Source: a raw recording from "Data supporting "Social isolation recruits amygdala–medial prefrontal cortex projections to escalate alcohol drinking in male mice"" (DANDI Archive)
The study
The authors ask how social isolation and the pathway from basolateral amygdala to medial prefrontal cortex affect alcohol drinking and neural responses to alcohol and social contact in male mice. Neurons are imaged with a head-mounted miniscope through an implanted GRIN lens.

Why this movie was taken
It is one of many resident-intruder recordings, made before and after 14 days of isolation, with and without optogenetic stimulation of amygdala terminals. Here male mouse M1-3 is freely moving in its home cage before isolation, on a no-stimulation day. An unfamiliar juvenile was added roughly 50 s before the clip and is present throughout; contact times are not stored. One-photon imaging of prelimbic cortex; GCaMP7f (hSyn promoter) brightens when a neuron is active. Left: background-filtered fluorescence, fixed contrast. Right: each pixel minus its 25th percentile in this clip, a difference and not dF/F; the stored movie is 8-bit and looks band-pass filtered. Each frame averages 3 raw frames, about 0.3 s apart; 200 frames, 0 to 59.7 s, an excerpt of a longer session. No motion or bleaching correction was added. Scale not recorded; the picture may be rotated or mirrored.

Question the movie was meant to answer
What activity do prelimbic neurons show while a juvenile is in the cage, before isolation and without stimulation?

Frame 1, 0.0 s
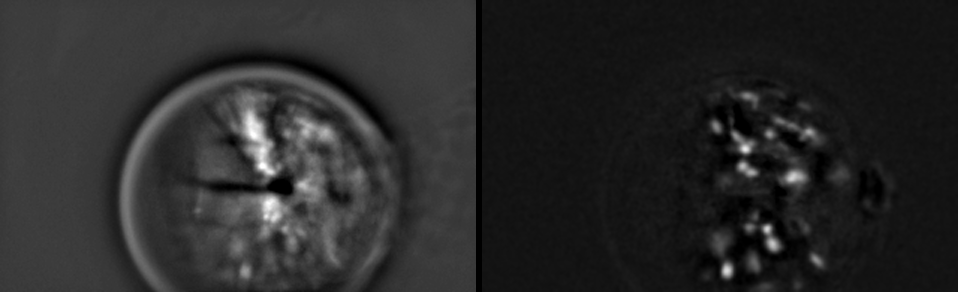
Prelimbic cortex, part of the medial prefrontal cortex, is seen through a GRIN lens in a freely moving male that already has an unfamiliar juvenile in his cage. Its pyramidal cells receive excitation from the basolateral amygdala, among other inputs, and are restrained by local interneurons. The hSyn promoter labels both classes, so cell type cannot be read here. When a neuron spikes, calcium enters through voltage-gated channels and GCaMP7f brightens; the glow outlasts the spikes by a few hundred milliseconds or more, so a spot reports recent firing. In other work, subsets of prefrontal cells rise or fall during social approach. This clip samples the pre-isolation state without stimulating amygdala terminals.

The network is already active: perhaps one to two dozen compact, soma-like spots exceed their own low baseline, in groups on either side of a dark streak that is probably a blood vessel. Neighbouring tissue stays near baseline, suggesting sparse firing rather than a uniform wave. The side of the lens with little fluorescence shows almost no active cells, perhaps from poor expression or focus. The elongated streaks paired with dark patches may partly be tissue displacement, so I trust the round spots most. One frame cannot show whether these cells are rising or decaying, or link them to contact.

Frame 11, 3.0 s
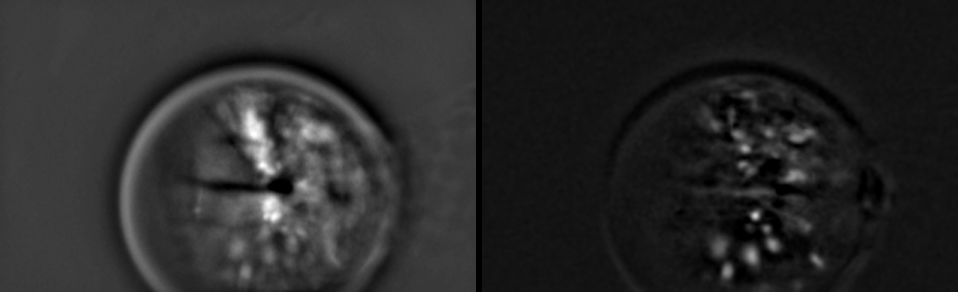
Individual prelimbic neurons are changing their firing independently, so the active set is turning over rather than the whole network rising or falling. Just below the presumed vessel, one compact cell goes from barely above baseline to among the brightest within about a second, and a larger soma-like spot deeper in that group climbs alongside it. Both peak near 1.2 s and have lost about a fifth to a quarter of that signal by 3.0 s. A burst followed by slow calcium clearance would explain this; later spikes are possible but not required. Meanwhile two small neighbours dim gradually, consistent with calcium clearance as firing slows. Opposite changes in adjacent cells argue against a shared brightness artefact; local inhibition could contribute, but this cannot test it.

Above the vessel, one elongated spot gains calcium steadily from about 0.3 s, while several other cells fade slightly but remain active. Their sharper, patchy loss at 3.0 s coincides with displacement along the vessel and lens rim, so I would not read it as sudden silencing. Without contact times, none of this can be tied to the juvenile.

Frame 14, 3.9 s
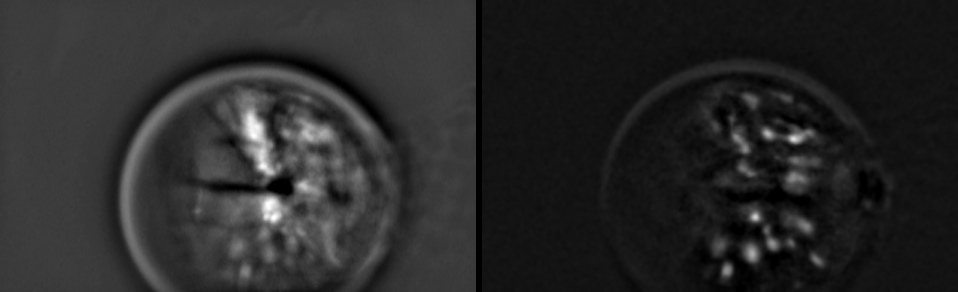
Cells above the presumed vessel reappear as the tissue shifts back, which supports reading their patchy loss at 3.0 s as displacement rather than silencing. The vessel and lens-rim differences reverse sign over the same interval, so the shift has passed to the other side of its usual position and now biases brightness the opposite way.

Against that background, one round, soma-like spot and the elongated spot beside it brighten to 3.9 s, while cells in the nearby column stay level or dim slightly. The elongated spot was already rising before 3.0 s and climbs in every frame through both directions of the shift, so it is probably firing; the round one strengthens alongside it, perhaps from shared excitatory input, although one second cannot establish synchrony. A pair below the vessel, on the side nearer the lens edge, also strengthens, but there displacement could contribute more.

The compact cell just below the vessel and the larger soma deeper in that group stop fading and recover slightly. A few further spikes could do this, but so could the shift.

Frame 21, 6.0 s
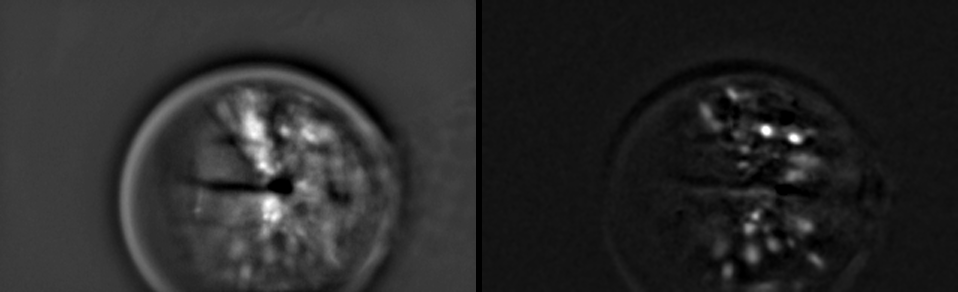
Two neighbouring prelimbic neurons above the presumed vessel are now firing strongly together, while several other cells quieten. The round cell and its elongated partner, which now resolves into a compact soma-like spot with a dimmer tail, brighten steadily to about 5.4 s and stay bright at 6.0 s. Their rise continues as the rim signal fades and the tissue settles, so displacement is no longer a good explanation. A build-up over more than a second suggests repeated spiking that adds calcium faster than it is cleared. Shared input could drive both, though overlapping glow may exaggerate their similarity.

The nearby column dims, as do the compact cell below the vessel and the larger deeper soma. Their slow loss, mostly before the new displacement at 6.0 s, fits waning firing and calcium clearance, though the settling tissue may contribute. Beside the compact cell, a faint neighbour appears by 5.4 s and strengthens; its early rise probably reflects firing, but the jump at 6.0 s is less certain.

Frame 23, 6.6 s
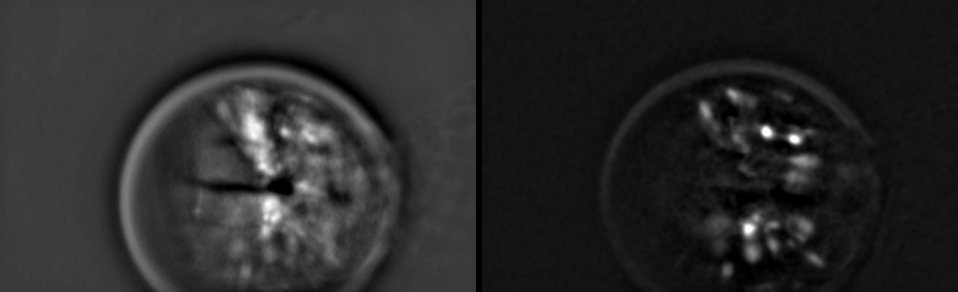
The compact cell's faint neighbour now fires strongly, while the two neurons above the presumed vessel keep their high calcium. The neighbour becomes the brightest cell below the vessel by 6.6 s. It goes on climbing at 6.3 s, when the vessel difference has nearly vanished, and at 6.6 s, when the shift has reversed, so displacement cannot explain it and repeated spiking probably does. The compact cell itself keeps fading, and the larger soma deeper in the group barely changes. Closely spaced cells here therefore fire separately rather than following one shared drive.

The bright pair above the vessel holds or still gains slightly as the tissue moves, consistent with continued firing, though slow GCaMP7f decay also contributes. At the upper end of the column, two more spots strengthen through both directions of the shift, so they are probably joining the active set.

A diffuse glow beside the neighbour and a curved spot on its other side also appear. They could be out-of-focus cells or neuropil, but the vessel and rim differences return at 6.6 s, so I would not count them as newly active neurons.

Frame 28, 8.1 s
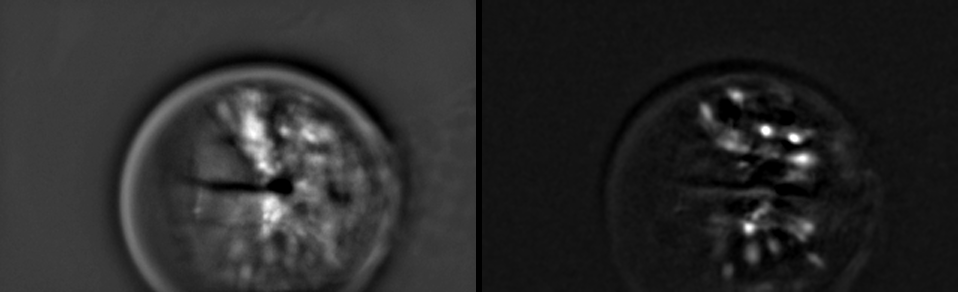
A third prelimbic neuron probably joins the active pair above the presumed vessel, while the cell that has just fired below the vessel winds down. The newcomer, an oval spot between the pair and the vessel, brightens steadily from 6.6 to 7.8 s and stays bright at 8.1 s. Much of that rise comes while the rim signal is nearly flat, and a gradual build-up fits repeated spiking that adds calcium faster than it is cleared. Its dimmer neighbour nearer the vessel weakens slightly, so a slow shift across the vessel could exaggerate the contrast between them.

The pair itself remains bright, but its members begin to part: the round cell peaks near 6.9 s and has started to fade by 8.1 s, while its partner holds level. Below the vessel, the newly active cell also peaks near 6.9 s and then declines, consistent with calcium clearance after a burst; the compact cell and the larger deeper soma change little. The diffuse glow and curved spot beside them fade as the tissue moves, supporting the decision not to count them.

The two spots at the upper end of the column peak at about 7–8 s, and a broad patch by the column strengthens until about 7.5 s, perhaps overlapping cells or neuropil. The vessel and rim differences reverse by 8.1 s, making the newest fine streaks displacement.

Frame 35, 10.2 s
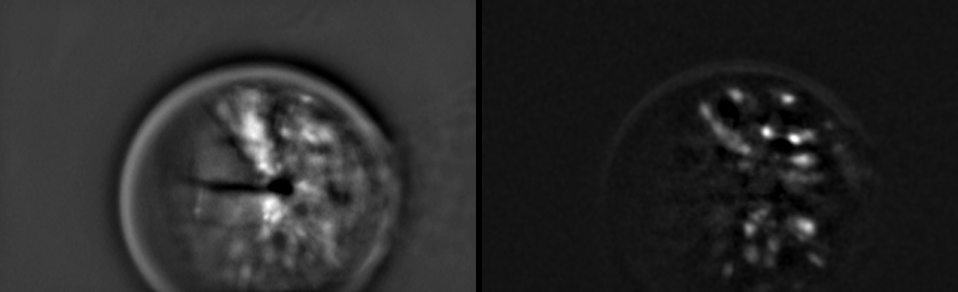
Activity is passing between prelimbic neurons again: one cell near the upper lens edge and another below the presumed vessel, on its lens-edge side, gain calcium while earlier active cells wind down. The upper cell is barely detectable at 8.1 s and brightens almost stepwise to 10.2 s. The lower one strengthens mainly to about 9.0 s, then holds as a rounder, soma-like spot. Vessel and rim differences shrink over most of this time, so recovery from displacement may explain part of both rises. The upper cell's continued climb after 9.0 s, when those differences are small, better supports repeated spiking.

The third neuron of the upper trio fades gradually after its build-up, as does the cell below the vessel that fired at about 6.3 s, fitting slower firing and calcium clearance. In the pair, the round member has lost about a quarter of its signal since 8.1 s and its partner only about a tenth, so the trio is no longer changing as a unit.

The column lengthens into a curved band at 9.9–10.2 s. Two of its cells already brighten at 9.9 s, before the rim difference reverses and while the tissue has hardly moved since 9.6 s, so the band probably includes new firing.

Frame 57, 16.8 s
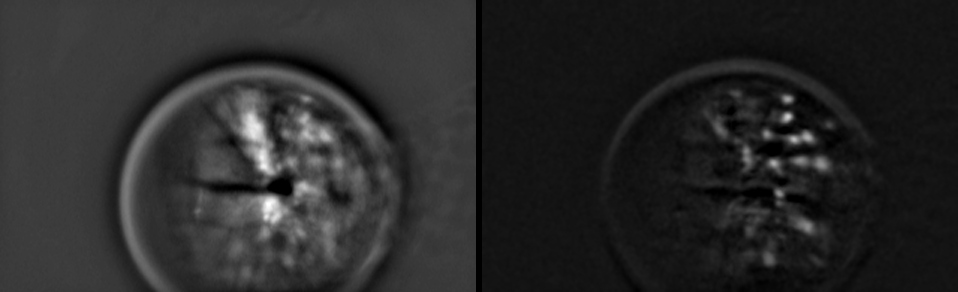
The active set keeps turning over: column neurons fire early in this interval, while the long-active pair above the vessel winds down. By 11.4 s two compact spots stand out within the curved band, climbing through small, changing shifts. An oval cell beside the column's foot and a spot deep below the vessel start within about a second of them, so shared input is possible. The two column cells then fade over several seconds, fitting calcium clearance. A broad, soft patch beside the column rises and disappears over a similar period, probably an out-of-focus cell or neuropil.

The pair dims gradually, but the elongated cell's "tail" persists as a separate spot that nearly matches it by the end of the interval, so it is probably another neuron. The third neuron also fades while a neighbour nearer the lens edge strengthens, suggesting a local handover. Most earlier active cells below the vessel weaken.

A spot at the vessel's tip climbs from 12.3 to 14.1 s and holds while the shift changes direction, so it is probably a neuron. Another, above the pair, starts by about 15 s and keeps rising through small shifts, which looks like firing; only its last step, at 16.8 s, coincides with renewed vessel and rim shifts.

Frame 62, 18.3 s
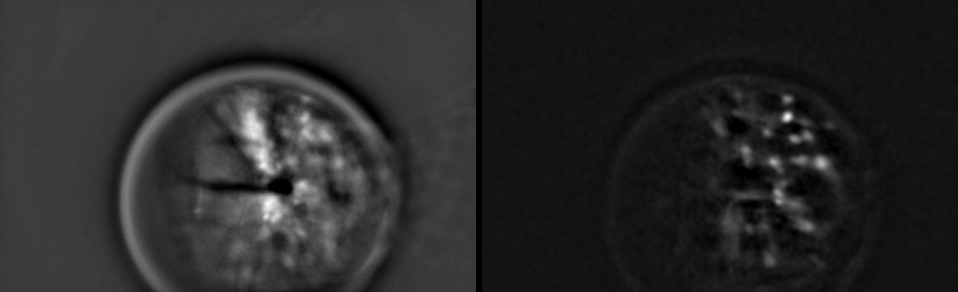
A neuron just above the fading pair is probably still firing: it stays bright through 17.1–17.7 s while the vessel and rim differences shrink, then becomes the brightest cell by 18.3 s. That persistence strengthens the case for real activity, although the last step coincides with a reversed shift. The pair below it and the small spot beside them dim gradually, as expected if spiking wanes and calcium is cleared. This divergence between close neighbours argues against a shared brightness change. The cell nearer the lens edge that took over from the third neuron stays bright.

A second cell probably joins the one at the vessel's tip. The first spot keeps its brightness as the vessel difference passes from dark through near zero to bright, and a smaller spot just deeper climbs steadily over the same frames, which a shift that reverses could not produce. Below the vessel, the elongated soma weakens. Diffuse patches strengthen from 17.4 s, perhaps out-of-focus cells or neuropil, but the arc and line by the vessel look like displacement.

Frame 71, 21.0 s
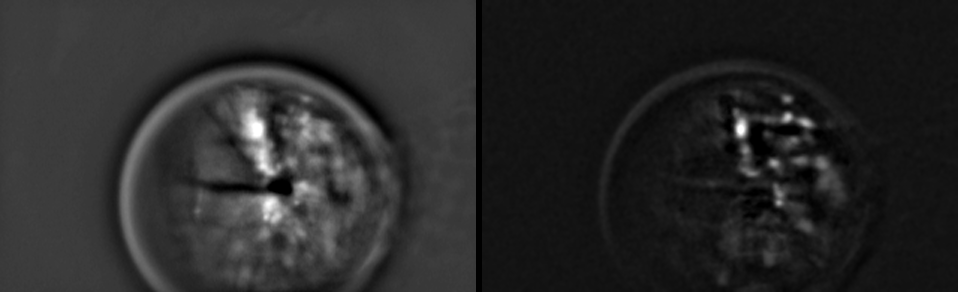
The column of prelimbic cells above the vessel becomes active again, led by one neuron that probably fires repeatedly. An elongated, soma-like spot high in the column emerges by 19.2 s and climbs to become the brightest cell by 21.0 s, where it also stands out in the fluorescence itself. It does not dim when the rim difference weakens at 20.1 s, which favours calcium building up faster than it is cleared, though the last step coincides with a renewed rim and vessel shift. A column cell below it brightens first, to about 19.2–19.8 s, then declines, so the column is not acting as one unit.

The neuron above the old pair fades slowly while its neighbour toward the lens edge strengthens, perhaps another local handover. The cell that replaced the third neuron also wanes. A broad patch beside it grows from 19.2 s, possibly neuropil or an out-of-focus cell. The arc below the vessel fades as the shift reverses, supporting displacement.

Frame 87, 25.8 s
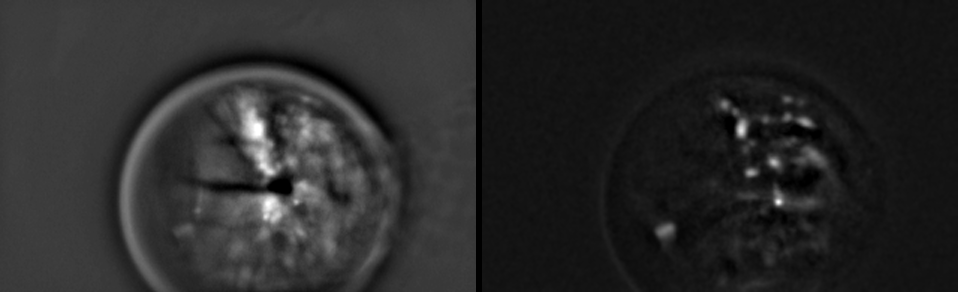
A neuron, or a small group, on the previously quiet side of the lens probably starts firing. A wedge-shaped patch barely detectable at 23.4 s appears by 24.3 s and brightens to 25.8 s, and it also emerges in the fluorescence itself. It grows while the rim difference fades and nothing beside it brightens, so displacement is unlikely. The build-up fits repeated spiking; its breadth suggests an out-of-focus cell or overlapping cells. This side therefore does contain GCaMP7f-expressing tissue, so its earlier silence cannot all be missing expression.

At the foot of the column, one cell brightens sharply from 21.3 s, mostly before the large shift at 21.9 s, then loses half its signal over about four seconds. That fast rise and slow fall suggest a burst followed by calcium clearance. A fainter spot at the upper end of the column appears over the same second and then holds. The column's leading neuron stays bright but dims gradually after about 24 s, while the oval cell beside the column's foot strengthens to about 23.7 s before easing back.

The spot below the vessel's tip almost doubles by 23.1 s and stays high as the shift lapses and the arc fades, so it is probably firing. The broad patch becoming a curved band remains ambiguous.

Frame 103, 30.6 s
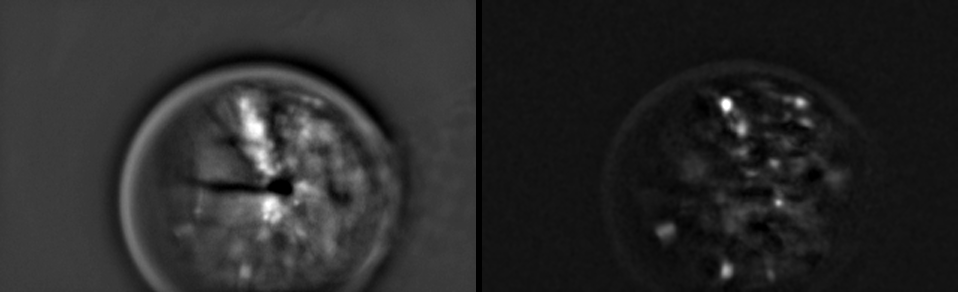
Two prelimbic neurons far apart, one at the upper end of the column and one deep below the vessel, start firing within about a second of each other. The column cell, faintly bright since about 22 s, strengthens from 28.8 s and becomes the brightest cell by 30.6 s; the deep cell, near the edge of the recorded field, emerges at 28.8–29.1 s and is clear in the fluorescence itself by 30.6 s. Both keep rising as the rim difference weakens at 29.7 s, favouring spiking over displacement. Shared input is possible, but one co-occurrence may be chance. A cell near the upper lens edge climbs more gradually from about 28 s.

The column's former leader and the cells near its foot dim, while the wedge-shaped patch peaks near 27.0 s and then fades slowly, consistent with waning firing and calcium clearance. A spot below the vessel appears during displacement at 26.7 s but outlasts it, fading over about three seconds, so it probably includes a real transient. Soft patches at 30.6 s could be neuropil or out-of-focus cells.

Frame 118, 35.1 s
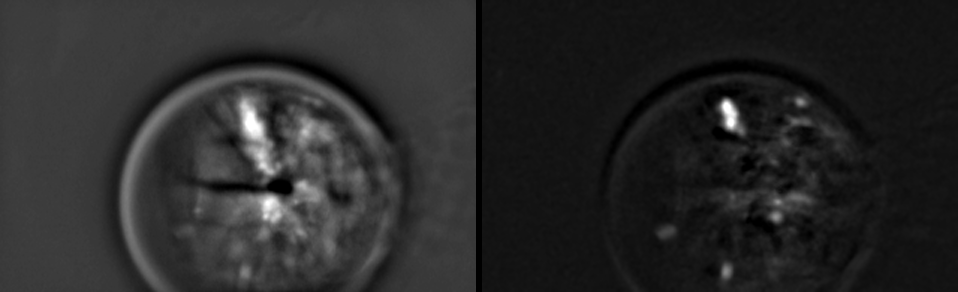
A second neuron at the upper end of the column joins the one that fired at 30.6 s. From about 32.4 s a neighbour just below it strengthens through small, changing shifts, and by 35.1 s the two form distinct lobes that also brighten the fluorescence itself. The stepwise recruitment could reflect shared or local excitation, though the last gain coincides with a strong rim shift. The darkening beside them is probably undershoot from the band-pass filter, so I would not read it as inhibition.

The first column cell peaks near 31.5 s and, although still bright, has lost more than a third of its signal by 35.1 s. The deep cell below the vessel peaks at the same moment and has lost about half, so the two distant cells rise and fall nearly in parallel after their near-simultaneous onset. Slow calcium clearance after one bout of firing in each would explain this, and a shared input remains possible. The column's former leader, the wedge-shaped patch and the cell near the upper lens edge also wane slowly.

A round spot below the vessel's tip starts faintly at 34.2 s and climbs in each frame to 35.1 s. Its largest gains come before the strong shift, so it is probably a neuron beginning to fire.

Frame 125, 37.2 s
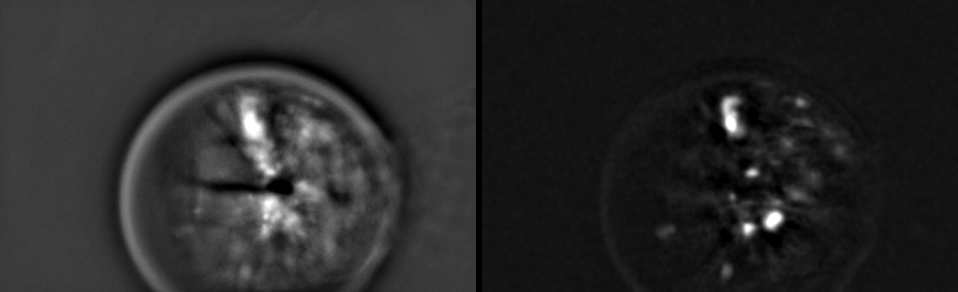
Three prelimbic neurons around the presumed vessel's tip start or strengthen firing one after another, within about two seconds. The round spot below the tip climbs steadily to become one of the brightest cells while the rim difference fades, which supports repeated spiking. By 36.6 s it is larger and oval, perhaps because an overlapping neighbour has joined it. A cell at the column's foot, just above the tip, emerges at 35.4 s, plateaus by about 36.0 s and dims slightly by 37.2 s, fitting a short burst. A third, beside the oval spot, appears only at 36.6 s and brightens quickly. It lies at the site of the cell that fired at about 6.3 s, and the foot cell at the site of the burst near 21.9 s, so both are probably the same neurons recruited again. A softer patch on the tip's lens-edge side peaks near 36.0 s and fades. These staggered starts could reflect shared input or local excitation, but do not show that one cell drives another.

In the upper column, the first neuron dims while its lower partner stays bright, so they are separating after their joint activity. A faint hook at their top may be another cell. The deep cell and wedge-shaped patch keep fading, fitting calcium clearance.

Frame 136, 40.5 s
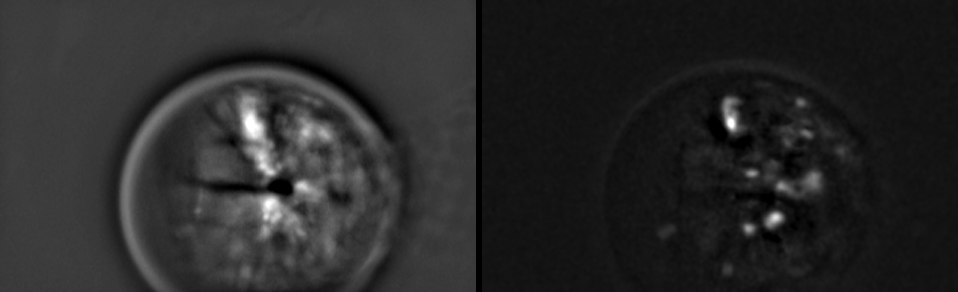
Activity shifts sideways: the prelimbic neurons below the vessel's tip wind down while a new group on the tip's lens-edge side becomes active. The oval spot and its neighbour stay bright to about 37.8 s, then dim together, losing roughly two-fifths to a half by 40.5 s. The neighbour's fall matches the one after its earlier burst, when it also halved in about three seconds, so this pace probably reflects the cell's own calcium handling at least as much as tapering firing. GCaMP7f itself binds calcium, and added buffer slows calcium kinetics in other neurons (PMC2034355). The oval keeps a single peak as it dims, so it cannot be resolved into two cells.

The new group begins as a broad patch that strengthens from about 37 to 39.3 s and then roughly holds while the rim difference darkens, weakens and changes again. This persistence favours real activity, though its soft edges suggest an out-of-focus cell, several cells or neuropil. A smaller spot nearer the vessel emerges by 39.0–39.3 s and is stronger at 40.5 s. The band joining them appears only as the tissue shifts back, so it remains ambiguous.

The upper column pair fades slowly, its lower member remaining brighter, while the deep cell continues to fade.

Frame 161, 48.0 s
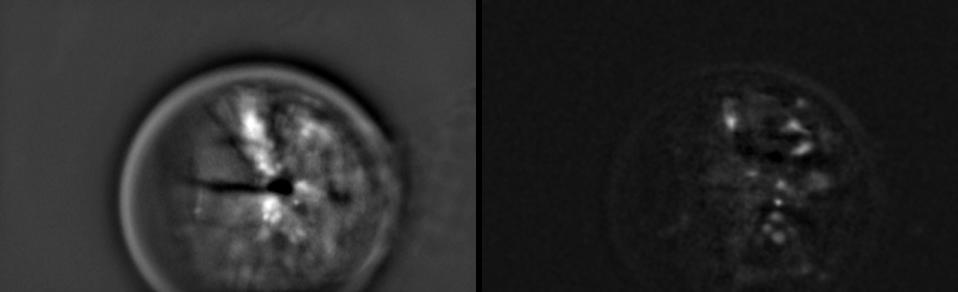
Firing passes from prelimbic cells below the vessel's tip to a pair nearer the upper lens edge. A new neuron deep to the oval lights up from 41.1 s and is the brightest of its group by 42.3 s. A smaller soma-like spot between it and the oval rises from about 41.7 s, while the oval's own peak goes on fading, so the middle cell starts late rather than being part of the oval revealed. Neighbours recruited less than a second apart could share input or excite one another. The newcomer loses half its signal in about three seconds and the whole trio dims to 48.0 s, a pace common to cells in this clip, so slow calcium clearance may be enough. A very small spot nearer the vessel climbs from about 41.4 to 45 s through changing shifts; it sits where a cell was bright from 22 s, which is probably active again.

At the column's foot, one cell peaks near 44.1 s and fades by 48.0 s, resembling a short burst, and a soft patch beside the upper column flares at 42.0–42.6 s. Near the upper lens edge, one cell rises from 42.3 s, peaks near 44 s and fades slowly; an elongated neighbour follows from about 44.7 s and strengthens to 48.0 s while the rim difference is weak, favouring firing. Shared input could recruit both.

The band joining the lateral patch to its neighbour breaks up, so it was probably displacement. The upper column pair keeps fading.

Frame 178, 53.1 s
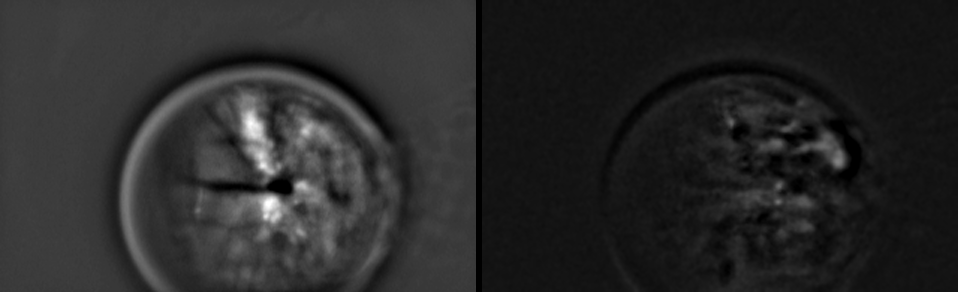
Most active prelimbic cells wind down while a broad signal of doubtful origin appears at the lens edge, beside the recently active pair. An oval patch, absent at 50.1 s, appears by 50.4 s, brightens through 51.3 s and then stays almost flat while the rim difference goes from bright through near zero to dark, so whole-field displacement alone cannot explain it. A dark crescent deepens beside it in step. Neurons in this clip rise and then decay over seconds, whereas the patch shows no decay by 53.1 s. It also starts during a prolonged shift. A lasting local optical change at the lens edge is therefore at least as likely as sustained firing in an out-of-focus cell, overlapping cells or neuropil, and I would not count it as a neuron. The arm joining it to the pair by 52.2 s is similarly uncertain.

The pair dims gradually, as do the upper column cells, the three cells below the vessel's tip and the lateral patch, fitting waning firing and calcium clearance. A spot at the vessel's tip jumps with displacement at 49.8–50.4 s but outlasts it to 52.2 s, so it may include firing. Between the column and the pair, a soft patch strengthens from about 51.6 s, before the shift at 53.1 s, so it may include activity, whereas the other new patches accompany that shift.

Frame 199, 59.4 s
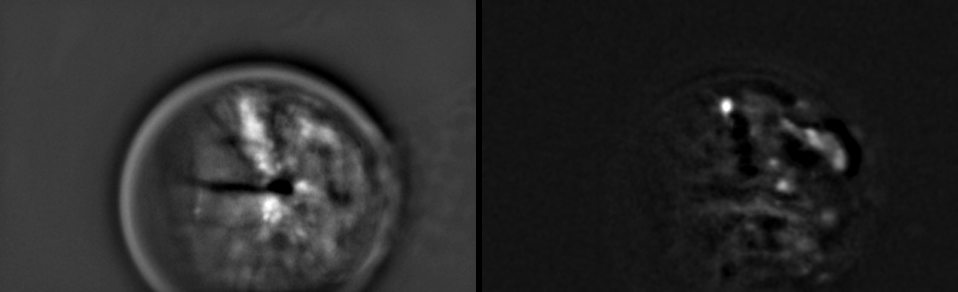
One prelimbic neuron at the upper end of the column fires strongly as the clip ends. It is absent at 57.3 s, clear at 58.2 s and the brightest cell by 59.4 s, just as the rim difference nearly vanishes, so displacement cannot easily explain it. It lies at the same place as the neuron that fired at 30.6 s, to well within a soma's width, so it is probably that neuron active again.

Two compact cells on the lens-edge side of the vessel's tip join earlier: both strengthen from about 56 s, while the tissue settles after a shift, and hold from about 58 s. A distinct lobe beside the lens-edge patch starts at about the same time and keeps brightening to 59.1 s, perhaps another cell. Shared input could recruit these three, with the column cell following about a second and a half later.

The lens-edge patch itself persists for about nine seconds without decaying, favouring a lasting optical change over a burst. Much of the column falls below its baseline, which could be reduced firing, a focus change or filter undershoot. The streak below the vessel at 59.4 s is probably displacement.

Overall, small, changing subsets fire, with no demonstrated link to juvenile contact.

